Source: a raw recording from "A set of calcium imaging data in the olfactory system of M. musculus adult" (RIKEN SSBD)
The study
In vivo two-photon calcium imaging of the adult mouse olfactory system, from sensory neurons to mitral/tufted cells, comparing activity during nasal airflow and during odors at several dilutions.

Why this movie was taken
It is one trial of a concentration series that also includes octylamine, other dilutions and a blank. The mouse is alive and tracheotomized, with artificial sniffing, one cycle per 0.6 s (inferred). The olfactory bulb is imaged; the GCaMP3 signal is thought to come from mitral/tufted dendrites in glomeruli (inferred). The odor is 'Pna', probably phenethylamine, 1:300 (read from the file label). Stimulus times are not recorded; onset near 55 s is inferred from signal timing in sampled trials of the series. Both panels show the same 509 x 24 µm strip (0.66 µm per pixel). Top: fluorescence in gray, lightly smoothed. Bottom: dF/F against the mean of 48-53 s, blurred: black no change, red +30%, yellow +80%, white +150% or more, blue -25%, cyan -50%. There are 207 frames, 0.106 s apart, each the mean of 3 scans, from 48.0 to 69.8 s of a 73 s recording. There is no motion or bleaching correction, and detector offset is not subtracted.

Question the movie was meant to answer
Does fluorescence in this strip change during the odor trial, and if so where, when, in which direction and with what relation to the sniff cycle?

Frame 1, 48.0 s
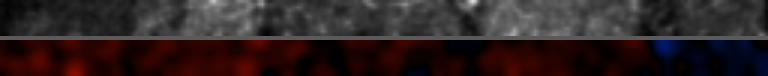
The mouse olfactory bulb is at rest here, about 7 s before the inferred odor onset. Each glomerulus is a ball of neuropil where axons of sensory neurons sharing one receptor release glutamate onto mitral and tufted cell dendrites, while periglomerular, short-axon and, deeper down, granule cells restrain the output. Calcium entering the active dendrites brightens GCaMP3, which probably reports mitral/tufted activity, lagging and smoothing the spikes beneath it. Brighter patches of neuropil, separated by dim gaps that may be interglomerular spaces or vessels, suggest that the strip crosses several glomeruli, though it is too narrow to outline them.

Artificial sniffing draws air over the epithelium every 0.6 s. Airflow alone can drive sensory neurons in other work, partly mechanically, so the baseline need not be silent. Probable phenethylamine at 1:300 now tests which glomeruli are excited or suppressed; amines are known to activate TAAR and other receptors, and a strong dose may also recruit lateral inhibition.

Most of the neuropil sits modestly above its own 48–53 s mean, while the region beyond one dark gap sits slightly below it. That could be one phase of a sniff-driven rhythm, spontaneous activity, slow drift or noise; a single frame cannot say which.

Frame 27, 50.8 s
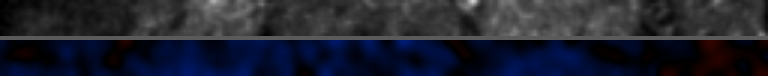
The bulb is still before the inferred odor onset, but its resting signal is rhythmic. Through this interval most of the neuropil rises and falls together, about 5–8% above and below its mean, with peaks near 48.1, 48.7, 49.3, 49.9 and 50.5 s and troughs between them, the latest at 50.8 s. Four repeats spaced 0.6 s apart match the artificial airflow cycle. Probably each airflow pulse excites sensory neurons, and mitral/tufted dendritic calcium rises and decays with it; in other work sensory axons and mitral/tufted cells lock to the sniff even without odor [PMC7378796]. The dim middle neuropil tends to peak slightly before the bright patches.

The neuropil beyond the dark gap swings less, only a few percent, and tends to do the reverse: it is raised near 48.4, 50.2 and 50.8 s, when the rest is low. It may belong to glomeruli that respond later in the sniff or are inhibited while their neighbours are active. Tissue moving in depth could also produce small opposite changes. These reversals make slow drift a poor explanation for the first frame. No lasting response has appeared.

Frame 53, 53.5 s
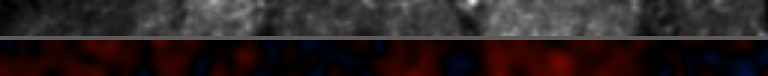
The bulb is still in its resting rhythm, with no sign yet of an odor response. Most of the neuropil peaks near 51.1, 51.7, 52.2 and 52.9 s, falls below its mean after each, and is above it again at 53.5 s. The peaks and troughs stay on the same 0.6 s cycle and keep about the same size, which strengthens the case for sniff-locked activity, probably airflow-evoked input from sensory neurons. The present rise, strongest in the broad bright neuropil before the dark gap at about 7%, is therefore best read as another cycle peak.

Glomeruli do not share exactly one time course: on the rise at 52.1 s the smaller bright patch is still slightly below its mean while its neighbours have already crossed theirs, and at 53.2–53.3 s its trough is deeper and longer. The region beyond the gap still tends to run opposite, but weakly.

Each fall takes about 0.2–0.3 s. GCaMP3 itself can release calcium with a half-time near 0.13 s at body temperature [PMC4630588], so dendritic calcium could produce this pace without help from tissue movement.

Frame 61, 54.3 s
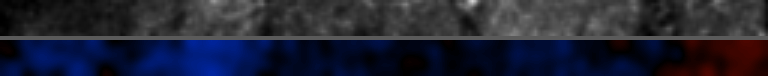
The bulb completes a full baseline cycle here, directly showing the roughly 0.6 s rhythm: most neuropil is high at 53.5 s, low at 53.8 s, recovered at 54.0 s and low again at 54.3 s. The broad bright neuropil swings about 7% above and 4% below its mean. Airflow-evoked input to mitral/tufted dendrites probably drives it.

The phase is staggered. The smaller bright patch falls first, already slightly below its mean at 53.6 s while the broad bright neuropil is still above, and it recovers only to its mean at 54.0 s after a deeper trough. It may belong to glomeruli with different sensory input or stronger local inhibition. Its weak recovery could also hint at a downward trend, but one cycle is too little to call odor suppression.

The neuropil beyond the dark gap rises by about 3–6% in both troughs, making its opposite behaviour clearer. The tissue shows no sideways shift in step with the cycle, and a tracheotomized mouse breathes apart from the nasal airflow, so ordinary breathing movement is an unlikely source of this rhythm; a depth movement driven by the airflow itself remains possible. No sustained odor response is evident.

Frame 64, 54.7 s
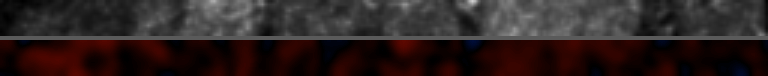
The bulb rises into another peak of its resting rhythm. The neuropil climbs from its 54.3 s trough to mostly above its mean by 54.6–54.7 s, about 1.2 s, or two cycles, after the 53.5 s peak. That timing fits airflow-evoked glutamate input renewing calcium in mitral/tufted dendrites better than an odor response, which is not expected until about 55 s.

The smaller bright patch again lags: it stays clearly low at 54.5 s while its neighbours are already mixed, and only reaches slightly above its mean at 54.7 s. Its full recovery weakens my earlier hint of a downward trend. Falling early and recovering late, it has a longer trough rather than a simple delay, perhaps from weaker input, stronger local inhibition or greater sensitivity to tissue movement.

The neuropil beyond the dark gap sinks from high to near its mean as the rest rises, but both are slightly raised at 54.6 s, so it is not an exact mirror. A shifted phase or movement in depth could each explain that.

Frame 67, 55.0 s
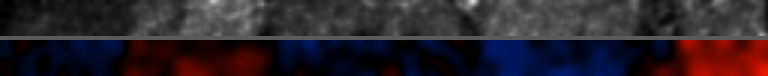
Two sets of glomeruli now break from the resting rhythm, probably the start of the odor response. The cycle first runs as expected: most neuropil falls from its peak toward a trough at 54.9 s, 0.6 s after the last one. Then, within about 0.1 s, the neuropil beyond the dark gap brightens from 5% to about 17% above its mean, well beyond its earlier swings, and the smaller bright patch switches from 4% below its mean to about 6% above. That level alone would fit a resting peak, but it comes at the wrong phase: the broad bright neuropil between them stays low, about 7% below its mean.

This selectivity suggests that the first odor-laden airflow has excited sensory neurons whose receptors bind the amine, driving calcium into mitral/tufted dendrites of their glomeruli. Tissue movement explains it less well, since the smaller patch had been falling early and recovering late and now rises first, without obvious sideways shift. The low neighbours may be inhibited, but they are close to their usual trough depth. Later cycles must show whether the rise lasts.

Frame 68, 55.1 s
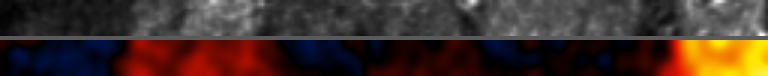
The glomerular neuropil beyond the dark gap is now strongly excited: its GCaMP3 signal climbs from about 17% to nearly 70% above its mean in 0.1 s, far outside the resting swings. So steep a rise suggests many sensory axons releasing glutamate nearly together as odor-laden air arrives, with mitral/tufted dendrites firing in bursts and admitting calcium faster than they clear it. The whole visible patch brightens while the gap stays dark and in place, which favours activity confined to one glomerulus or a close group over tissue movement.

The smaller bright patch also gains, but only to about 16%, perhaps because its receptors bind the amine less well or its input arrives later. That is now above its resting peaks. The broad bright neuropil between them returns from its trough to near its mean, as the resting cycle predicts, so its low value at 55.0 s gives no evidence for lateral inhibition. The dim neuropil at the opposite end remains slightly low, within its usual range.

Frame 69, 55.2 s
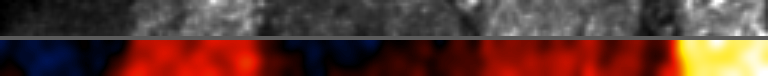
The excitation now reaches a third territory. The broad bright neuropil before the gap jumps from near its mean to roughly 20% above it within 0.1 s, up to 0.2 s after the first responders. A resting peak is due about now, so airflow-evoked input may account for part of this rise, but it is much steeper and larger than the earlier swings of 5–7%. Odor input is probably adding to it, perhaps later because these receptors bind the amine less tightly; in other work, glomeruli of lower-affinity receptors are thought to act later in the sniff [PMC12236928].

The glomerular neuropil beyond the gap still leads, now about 115% above its mean, so calcium is still entering its mitral/tufted dendrites faster than it is cleared. The smaller patch gains about as much as in the last step, to roughly 26%.

The dimmer neuropil stays near or slightly below its mean as the peak approaches. Lateral inhibition could be holding it down, but its depth is ordinary and uncorrected detector offset mutes changes in dim tissue.

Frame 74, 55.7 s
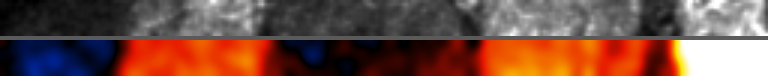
The odor response outlasts a sniff and gains a second step. In the broad bright neuropil, the signal climbs to roughly 33% above its mean by 55.3 s, sags to about 24% at 55.5 s, when a resting trough is due, then jumps to about 50% at 55.7 s. Calcium in mitral/tufted dendrites probably has too little time to clear between sniffs, so the next volley of sensory input builds on what remains. This second, larger step confirms that the earlier rise was more than a resting peak.

The neuropil beyond the gap does the same at a higher level: its fluorescence levels off near 145–150% at 55.4–55.5 s, then climbs to about 180% by 55.7 s, above the dF/F display limit. The smaller patch pauses near 27–29% and rises to about 40%.

The dim far-end neuropil sinks to about 7% below its mean and misses both expected peaks, whereas the dim middle neuropil dips and recovers in step with the sniff. A local loss of the rhythm is hard to explain by movement of the whole tissue, so lateral inhibition or depressed airflow input is more likely.

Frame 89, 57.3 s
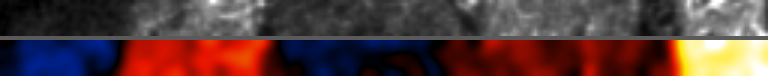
The three excited territories peak and then follow different time courses. The broad bright neuropil reaches its maximum, about 60% above its mean, at 55.8–55.9 s, then repeats smaller peaks near 52% at 56.5 s and 30% at 57.0 s, with troughs that sink from about 37% to 13% by 57.3 s. Its mitral/tufted dendrites thus still follow the sniff, but each volley leaves less calcium behind.

The smaller patch keeps most of its gain, with peaks near 43–45% and troughs near 30%. Beyond the gap the fluorescence also peaks at 55.8 s, at about 185%, and cycles with the sniff, its peaks falling to about 160% at 57.1 s and its trough to about 125% at 57.3 s. Receptor adaptation or growing inhibition, perhaps GABA acting on the sensory terminals, could weaken the broad group first. Falling odor concentration could too, if its receptors bind the amine weakly.

The far-end neuropil stays 8–11% low and has almost lost its sniff rhythm, while the smaller patch beside it keeps a strong one. That strengthens the case for sustained suppression, whether lateral inhibition or reduced airflow input. The dim middle neuropil mostly goes negative only in troughs.

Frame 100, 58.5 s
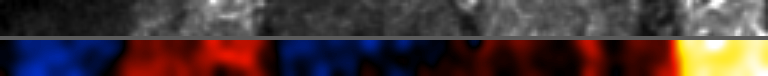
The odor response is now fading in all three excited territories, least steeply in the strongest one. In the broad bright neuropil, sniff-locked peaks about 0.6 s apart shrink from roughly 23% above the mean at 57.6 s to about 15% at 58.3 s, and the troughs at 57.9 and 58.5 s are near 5–7%. The mitral/tufted dendrites clear most of their extra calcium between sniffs. A narrow band within it stays higher, with peaks near 26% at 58.3 s, perhaps dendrites with different input.

The smaller patch declines more slowly, from a peak of about 37% at 57.6 s to 32% at 58.2 s; its lower level at 58.5 s, about 17%, is a sniff trough. It is already high at 57.5 s, before the broad neuropil peaks, so it still responds earlier in the sniff.

Beyond the gap, peaks ease from near 160% to just under 150%, with troughs near 115%. This graded persistence fits falling odor concentration hitting weaker-binding receptors first, though glomerulus-specific adaptation or inhibition remains possible. The far-end neuropil stays about 10% low at every phase, with hardly any sniff rhythm, whereas the dim middle goes a few percent low mainly in troughs.

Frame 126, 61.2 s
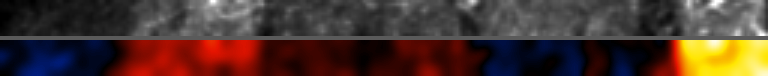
The bulb seems to be losing its odor drive at about 60.8–61.2 s, when several territories turn at once. Beyond the gap, sniff peaks have slipped slowly from about 136% at 58.9 s to 125% at 60.7 s; then the signal drops to about 76% by 61.0 s and its next peak reaches only about 88%. Over the same half second the far end, 8–11% low and nearly without rhythm until then, rises to about 5% low, and the dim middle climbs to about 7% above its mean, high for this territory. Release from inhibition as odor leaves would fit all three, though the stimulus offset is unrecorded.

The broad bright neuropil had faded earlier. Its peaks fall from about 10% above its mean at 58.9 s to 2–7%, and its troughs have been below the mean since 59.2 s, reaching about 7% low by 59.7 s; at 61.2 s it is slightly low. Receptor adaptation or inhibition could do this while odor persists. A narrow band within stays higher.

The smaller patch keeps cycling strongly, with peaks of 26–29% up to 60.6 s, and at 61.2 s it reaches about 21%. The dim middle peaks about 0.1 s before the broad neuropil, so their lows do not coincide exactly.

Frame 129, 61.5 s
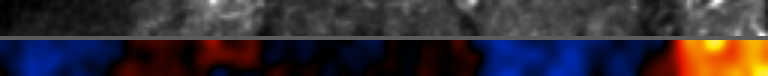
The bulb runs down the falling half of a sniff cycle, and every glomerular territory loses signal together. The smaller patch falls from about 21% above its mean to 5% in 0.3 s, its lowest since the odor response began, while the neuropil beyond the gap drops from about 88% to 56%. The dim middle slips from slightly raised to its mean, and the broad bright neuropil goes from slightly low to about 13% below, deeper than any earlier trough. A resting trough is due near 61.5 s, so mitral/tufted dendrites are probably clearing calcium between volleys of sensory input; one fall cannot show that the odor response has ended, but the new lows suggest less support from odor between sniffs.

The largest loss is where most calcium had accumulated, while the dark gap hardly changes, which favours real calcium decline. Shared tissue movement could still add to so common a drop. The broad neuropil's dip below its mean could also reflect after-odor inhibition. The far end slips back to about 9% low.

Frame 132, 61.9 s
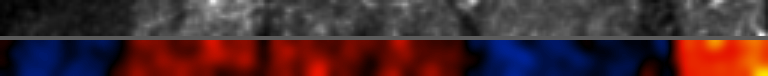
The bulb's territories part ways as the next sniff arrives. The smaller patch recovers from about 5% to 16% above its mean, and the dim middle neuropil jumps from its mean to about 16% by 61.8 s, mostly within the first 0.1–0.2 s. Airflow-evoked sensory input probably renews dendritic calcium in both. The middle now exceeds every earlier excursion, about twice its resting peak, so it may also be released from odor-driven inhibition. However, its gain concentrates on small bright structures that look clearer after 61.5 s, so a depth shift could contribute.

The broad bright neuropil stays 9–14% low although a peak is due around now, and recovers only a little. This supports the after-odor inhibition I suggested, or sensory input that has adapted.

Beyond the gap, the signal keeps sinking, from about 56% to 39%, while others rise. Its earlier fall was therefore not just a shared trough: mitral/tufted dendrites are probably clearing calcium faster than fading input restores it, although its resting phase also tended to oppose the rest. The far end stays about 7% low.

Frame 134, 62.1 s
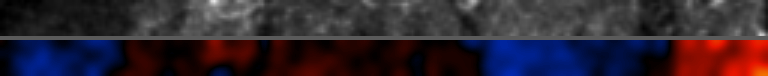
The bulb enters another sniff trough, now with little left of the odor response. The neuropil beyond the gap falls from about 39% to 22% above its mean, well under half its value one cycle earlier at 61.5 s. It has declined through a whole cycle without a clear rebound, halving in about 0.4 s. GCaMP3 itself can release calcium several times faster than that [PMC4630588], so calcium clearance in its mitral/tufted dendrites, or a little remaining input, probably sets the pace.

The smaller patch drops back to about 4%, close to its last trough. The dim middle loses most of its gain within 0.2 s, and its small bright structures fade with it. So brief a rise fits a sniff-locked pulse or depth shift better than a lasting release from inhibition.

The broad bright neuropil sinks again to about 12% low, much as at 61.5 s and with no intervening peak above its mean. This adds some support for after-odor inhibition or adapted input, although shared tissue movement may deepen the fall.

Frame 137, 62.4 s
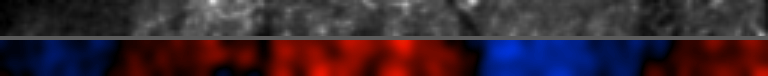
The dim middle neuropil gets another abrupt volley, while the broad bright neuropil beside it does not. The middle jumps from about 5% to 16% above its mean between 62.2 and 62.4 s, with spots near 25–30%. Its last rise began one cycle earlier, so this is probably airflow-evoked input to its dendrites, perhaps enlarged by rebound after odor-driven inhibition. The small bright structures return with it, so a cyclic depth shift remains possible.

The smaller patch sinks to its mean at 62.2 s and recovers only to about 7%, after its neighbour and less than half as far as a cycle ago, as if its early odor drive were gone and its lagging resting pattern returning.

The broad neuropil stays 14–15% low as the middle peaks. After-odor inhibition, or adapted sensory input, explains this better than an ordinary trough. Beyond the gap, the signal halves again to about 10%, consistent with calcium clearance without strong new input. The far end becomes slightly less suppressed.

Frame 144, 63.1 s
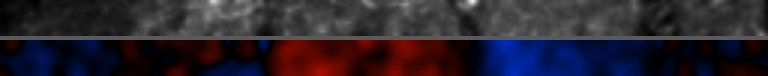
The strongest odor response has now run out: the neuropil beyond the gap sinks without a rebound from about 10% above its mean to its mean at 63.0–63.1 s. Its mitral/tufted dendrites have probably cleared their extra calcium with little new odor input.

The broad bright neuropil meanwhile reaches its lowest point, about 18% below its mean at 62.8 s, far under its resting troughs, and is still about 12% low at the following peak. Its small sniff swings continue around this depressed level. After-odor inhibition or adapted input fits, but a slow depth shift could lower it while raising the middle.

The dim middle neuropil keeps following the sniff. It fades to about 4–6% by 62.7–62.8 s, then jumps to 15% at 62.9 s, its third abrupt rise at about 0.6 s spacing, which fits airflow-evoked volleys. Its troughs now stay slightly positive, partly reviving the lasting release from inhibition I had set aside. The smaller patch dips about 6% below its mean at 62.8 s, then recovers later and only to about 4%, close to its lagging resting rhythm. The far end eases to 3–4% low.

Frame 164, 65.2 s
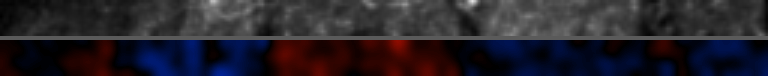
The bulb's after-odor state is now starting to relax toward rest. The broad bright neuropil is still about 12% low in the trough at 63.4 s, then each sniff peak comes closer to its mean: about 7% low at 63.8 s, 3% at 64.3 s and 2% at 64.9 s. Its troughs, still 10–12% low up to 64.6 s, reach only 8% at 65.1 s. Meanwhile the peaks of the dim middle ease more gently, from about 14% to 10%. Inhibition or sensory adaptation may be lifting from one as rebound fades in the other, though a slow depth shift reversing would look similar.

The middle still follows airflow, falling at 63.9 and 64.5 s with a peak between. By 65.0–65.1 s its trough reaches its mean, so the always-positive troughs I took as lasting release from inhibition were temporary.

The smaller patch swings between about 9% below and 4% above its mean, back near its resting range. Beyond the gap, the signal settles 3–4% low with hardly any rhythm, perhaps mild after-odor suppression. The far end regains its sniff swings and is slightly raised at 64.7–64.9 s and 65.2 s, so its suppression is probably ending.

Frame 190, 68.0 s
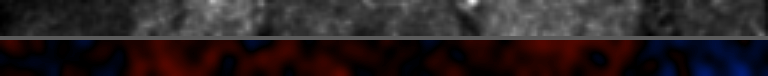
The bulb has largely returned to its resting rhythm, with most bright neuropil low at 65.7 s, raised at 66.6 s and raised again at 67.9–68.0 s, as a 0.6 s airflow cycle predicts. The broad bright neuropil, depressed after the odor, now rises above its mean at each sniff: its peaks grow from about 3% at 65.5 s to 8% at 67.8 s, close to those before the odor. Its inhibition or sensory adaptation has probably lifted, although a reversing depth shift remains possible.

The smaller patch is low at 65.2, 67.0 and 67.6 s, all at about the same phase, so its long resting trough is back, with peaks near 10%. The dim middle keeps peaks of 8–11% in every cycle and troughs near its mean, so airflow may still drive it more strongly than at baseline, when it peaked at 3–5%. The far end again swings around its mean, supporting the end of its suppression.

Only the most strongly excited neuropil, beyond the gap, stays about 2–6% low at every phase, even at 65.7 s, when it formerly rose. Local inhibition, sensory adaptation or calcium-dependent hyperpolarization could explain that aftereffect.

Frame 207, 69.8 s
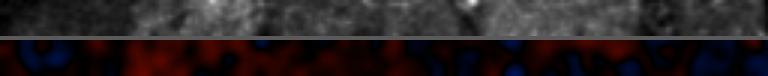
The bulb ends the movie in its sniff-driven rhythm, with only a faint trace of the odor response. The dim middle neuropil peaks at about 6–9% above its mean near 68.3, 69.0 and 69.6 s and falls to its mean in between. Airflow-evoked input may still be slightly stronger than at baseline, but its small bright structures brighten at each peak, as they did at rest, so cyclic depth movement could contribute.

The broad bright neuropil swings around its mean, peaking slightly after the middle and still low at 69.5 s as the middle rises, so its rise at 68.0 s was part of the rhythm rather than a lasting rebound. The smaller patch does much the same with larger swings, up to about 10%.

Beyond the gap, the most strongly excited neuropil stays about 2–6% low until 69.6 s and is only about 1% low at 69.7–69.8 s. Its aftereffect, perhaps inhibition or sensory adaptation, may be easing, though two frames are too few to be sure and uncorrected bleaching could leave a similar deficit.

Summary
Sensory axons release glutamate in glomeruli, driving calcium into dendrites, probably mitral/tufted, while local interneurons restrain them. GCaMP3 reports that calcium, slowly. From 48.0 to about 54.9 s the bulb shows fluctuations of about 5–8% on a 0.6 s rhythm, probably airflow-evoked input; tissue movement in depth is not excluded.

At 55.0 s the neuropil beyond the dark gap and the smaller bright patch brighten together; the broad bright neuropil between them follows by 55.2 s. All peak near 55.8 s: about 185% above the mean beyond the gap, 60% in the broad neuropil and 45% in the smaller patch. Meanwhile the dim far end sinks 8–11% and almost loses its sniff rhythm.

The broad neuropil fades first, from about 56 s, dips below its mean in troughs from 59.2 s, and reaches about 18% low at 62.8 s. The smaller patch fades more slowly. Beyond the gap, sniff peaks decline gently to about 125% at 60.7 s, then the signal collapses, reaching its mean near 63.0 s and going slightly below. At 60.8–61.2 s, as that collapse starts, the far end begins to recover and the dim middle rises, probably marking loss of odor drive. By 69.8 s resting fluctuations dominate.

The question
The movie answers most of it. Fluorescence clearly changes. Increases begin at 55.0–55.2 s in three territories, shown by the 55.0, 55.7 and 58.5 s frames, and the strongest is far too large and lasting to be resting rhythm. A blank trial of the series shows no such jump, and a weaker dose of the same odor repeats the pattern. Decreases are smaller: the far end is low at 58.5 and 62.1 s, and the broad neuropil from 61.5 to about 64.6 s. Slow shifts of about 10% also occur in the blank trial, so small late changes deserve caution.

The sniff relation is well supported: the 0.6 s period holds before, during and after the response, and the excited territories rise and fall with each cycle. Without a recorded airflow trace, however, phase is only relative. Stimulus times are unrecorded and onset was inferred from signals, so true latency and odor offset cannot be established.

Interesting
First, the broad neuropil goes from excited to below its mean while the stronger responder beyond the gap is still decaying. This could be local inhibition or sensory adaptation. I am fairly sure of the dip, which recurs at the weaker dose, but unsure of its cause. GABA receptor blockade and separate imaging of sensory axons would test it.

Second, the dim far end stays low from about 55.3 to 62 s and its sniff swing shrinks from about 3% to under 1%, while its neighbour keeps cycling. The blank lacks this, the weaker dose repeats it, and octylamine strongly excites the same region. Suppression of responsive glomeruli, by lateral inhibition or reduced airflow drive, is therefore more likely than a focus shift. Interneuron silencing and imaging of sensory axons would separate these.

Third, the neuropil beyond the gap weakly opposed its neighbours at rest, yet responded most strongly. Airflow may reach or inhibit these glomeruli at a different phase. I am least sure here: the opposition is only 1–2% and not consistent across trials, and movement could reverse the sign. Recording airflow, stopping it briefly and imaging several depths would test this.

